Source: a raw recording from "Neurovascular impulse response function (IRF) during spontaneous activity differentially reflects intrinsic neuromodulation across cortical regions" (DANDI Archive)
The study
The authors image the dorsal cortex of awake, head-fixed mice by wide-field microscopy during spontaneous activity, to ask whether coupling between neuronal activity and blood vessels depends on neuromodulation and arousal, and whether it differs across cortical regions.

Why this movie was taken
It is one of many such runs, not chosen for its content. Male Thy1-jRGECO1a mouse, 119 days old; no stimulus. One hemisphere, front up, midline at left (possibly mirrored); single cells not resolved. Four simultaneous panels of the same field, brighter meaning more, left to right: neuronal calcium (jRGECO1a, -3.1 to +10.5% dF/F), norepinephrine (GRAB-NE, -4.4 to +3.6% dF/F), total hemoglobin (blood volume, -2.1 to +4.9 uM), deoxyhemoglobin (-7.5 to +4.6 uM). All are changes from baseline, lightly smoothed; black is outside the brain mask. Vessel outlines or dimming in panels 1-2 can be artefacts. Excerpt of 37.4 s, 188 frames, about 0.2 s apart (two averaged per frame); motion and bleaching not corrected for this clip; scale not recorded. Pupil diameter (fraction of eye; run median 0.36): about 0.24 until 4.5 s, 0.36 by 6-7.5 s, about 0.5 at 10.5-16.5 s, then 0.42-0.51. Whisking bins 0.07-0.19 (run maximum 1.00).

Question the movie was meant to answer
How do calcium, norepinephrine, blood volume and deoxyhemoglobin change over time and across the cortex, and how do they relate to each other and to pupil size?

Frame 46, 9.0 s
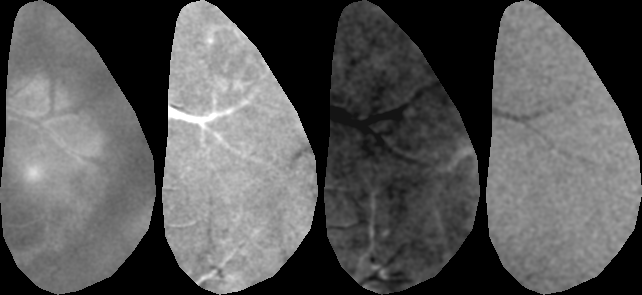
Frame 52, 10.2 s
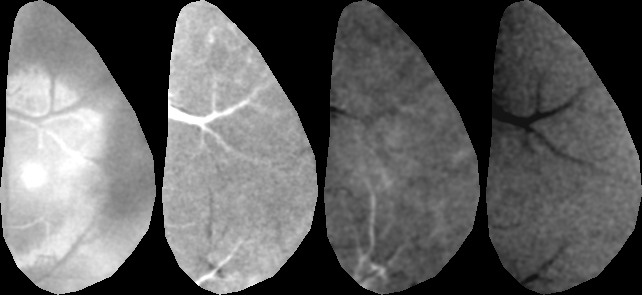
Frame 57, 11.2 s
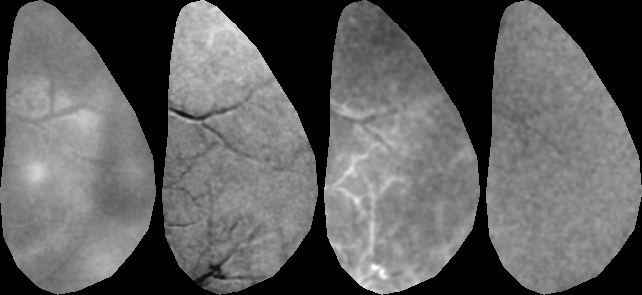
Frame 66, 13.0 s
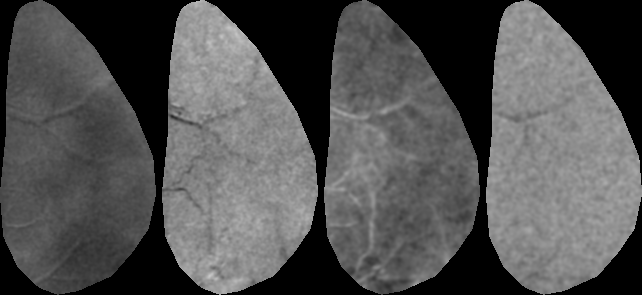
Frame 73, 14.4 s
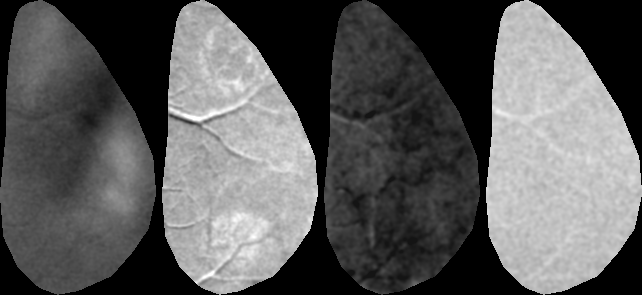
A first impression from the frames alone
Lateral neuronal events coincide with hemisphere-wide emptying of blood. Seen: a compact posterolateral or lateral calcium focus, often with frontal cortex and with central cortex quiet, appears near 7.4-8.2, 13.2-14.4, 21.2-21.8, 24.4-24.8, 33.0-33.6, 35.0-35.4 and 37.4 s. Nearly every time total hemoglobin is falling across the hemisphere or falls within about a second (8-9, 13.6-14.0, 21-21.8, 24.0-24.4, 33.6-34.0, 35.6 s), and GRAB-NE is rising or high. The fall near 27.6 s has no clear lateral event. The notes treat the lateral network and the global emptying as separate puzzles. Inference: they may be one event, such as a micro-arousal or small face movement that excites lateral cortex, quiets the medial network and, through norepinephrine or sympathetic tone, narrows vessels everywhere. The medial network does the opposite and is followed by filling. Loss of absorption during emptying would brighten calcium broadly and would not make a compact focus.

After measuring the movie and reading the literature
Side-cortex activity bursts accompany brief blood-volume drops
In one resting mouse, all seven brief moments when a patch at the side of the brain was more active than the rest came within a second of a sharp drop in blood volume across the imaged hemisphere; in five other clips 28 of 37 such moments did so too, one clip did not show it, and the cause is untested.

What speaks against the claim comes first. The link concerns lateral activity relative to the rest of cortex. With absolute lateral calcium it weakens (21 of 27 events, p=0.04), and with local hemoglobin removed it reverses (16 of 46 falling). One of five other movies lacks it. The proposed cause, arousal or face movement acting through norepinephrine, could not be tested: behaviour is binned over more than a second and no drug was given.

Within that limit, the observation is there. Seven posterolateral calcium events, often with frontal cortex bright and the centre dim, occur in 37 s. All seven coincide with falling blood volume and lie within 0.8 s of the seven steepest falls, where chance gives about two. The supposed exception near 27.6 s has its own event at 27.0 s. Because site and test were chosen on this movie, the other five are the fairer test: 28 of 37 events fall (p=0.0005), 13 of 15 in the same mouse and 15 of 22 in three others. Individually, three of five movies reach significance. Frontal sites do as well as the lateral one in the main movie.

Processing is not the evident source. Unsmoothed traces agree, and a surround reference with hemoglobin removed from both sites keeps the effect (38 of 55). One leakage test nearly removes it in two same-mouse movies (p=0.18), so inflation is possible. The patch's own vessels fill relative to the surround about a second later, as real neuronal activity should cause.

Blood volume begins to fall before the lateral peak and recovers within a second, so lateral activity is unlikely to drive it. A shared fluctuation is the best reading, about even odds. Ordinary coupling to falling medial and visual activity is the main rival: a model of that activity leaves a small residual, negative in six of six movies but significant alone in one (combined p=0.013). Pooled medial peaks were not followed by filling.

The norepinephrine claim is not supported as measured. Its trace mirrors blood volume without lag in four of five norepinephrine movies, as constriction or imperfect absorption correction would both produce. The source abstract does report norepinephrine-associated vasoconstriction.

The nearest paper opened, PMC11209646, links arousal to opposite frontal neuronal and hemodynamic changes. What remains new is only the sub-second coincidence with a hemisphere-wide fall. The full source paper was not found. Full runs with face video and adrenergic block would decide.

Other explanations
1. Ordinary coupling, the fall being the loss of medial or visual activity (about 30%). For: after a ridge model of global, medial and visual calcium history the residual at events is small and significant alone in 1 of 6 movies (main -0.14, p=0.16; rec_16124026 -0.03, p=0.36). The sign reversal for absolute PL calcium also fits. Against: residual negative in 6 of 6, combined p=0.013; events without a preceding medial burst. 
2. Hemoglobin absorption leaking into calcium (about 10% as whole cause). For: the group's methods paper describes correction of the green fluorophore; I saw none described for red in the passages read. Regressing out local hemoglobin plus global calcium leaves -0.10 uM/s, p=0.18, in the two held-out same-mouse movies. Against: the same test keeps other mice (19 of 28, p=0.001); PL minus surround with both sites' hemoglobin removed keeps all subsets (38 of 55, p=0.0002); events made from the inverted HbT contrast give 18 of 26, p=0.11, and from HbR contrast 15 of 42, p=0.94; calcium contrast correlates positively with HbT contrast, not negatively as dimming would (all). 
3. NE-driven constriction from the same arousal: possible sub-case, not separable from contamination. NE against HbT at zero lag is -0.61 to -0.90 in four NE movies, -0.08 in rec_16123998 and +0.18 with the acetylcholine sensor. 
4. Brain movement: motion index not raised (p=0.18-0.76), though this index, built from processed frames, had no positive control. 
5. Shared slow rhythm or chance: power overlaps near 0.08-0.16 Hz; circular shifts keep each rhythm, but clips are short with 4-12 events.

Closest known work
Nearest: PMC11209646 (opened), wide-field voltage and hemodynamics in awake mice. Same: with arousal, frontal neuronal signal rises while frontal hemodynamics fall, about 1 s later; it cites a somatosensory pupil-hemodynamic correlation of -0.37 at 1.3 s. Differs: correlations with pupil, positive hemodynamics in barrel cortex, no discrete lateral events and no hemisphere-wide fall. Left as new: the sub-second coincidence of relative lateral-frontal activation with a hemisphere-wide fall, in these short clips only. 
PMC4922613 (opened): global hemodynamic component tied to pupil, noradrenergic tone suggested. 
PMC8802326 (opened): movement raises flow in some cortical areas and lowers it in others. 
PMC7758068 (opened): sleep-wake vascular changes, rapid constriction on waking. 
PMC11177117 (opened): the imaging method.

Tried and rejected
Absolute PL calcium with hemoglobin removed: opposite sign, so the claim is narrowed to relative activity. Clip-wide partial correlation of PL with HbT slope given global and medial calcium: r=-0.21, p=0.10 in the main movie. NE as measured mediator: inseparable from HbT. Medial peaks as positive control for filling: failed; delayed local filling at PL worked instead. PL as unique site: rejected. Model with NE as predictor (R2 0.52-0.95): set aside as circular. Could processing have produced it? Two-frame averaging and smoothing blur timing to about 0.2-0.4 s but the unsmoothed trace gives the same result; under 0.4% of pixels clip. Subtracting the global mean builds in opposition to the medial network; the surround version avoids that mean but remains relative. The main clip was drawn from the half of the run where pupil varies most, so rates may not represent the run.

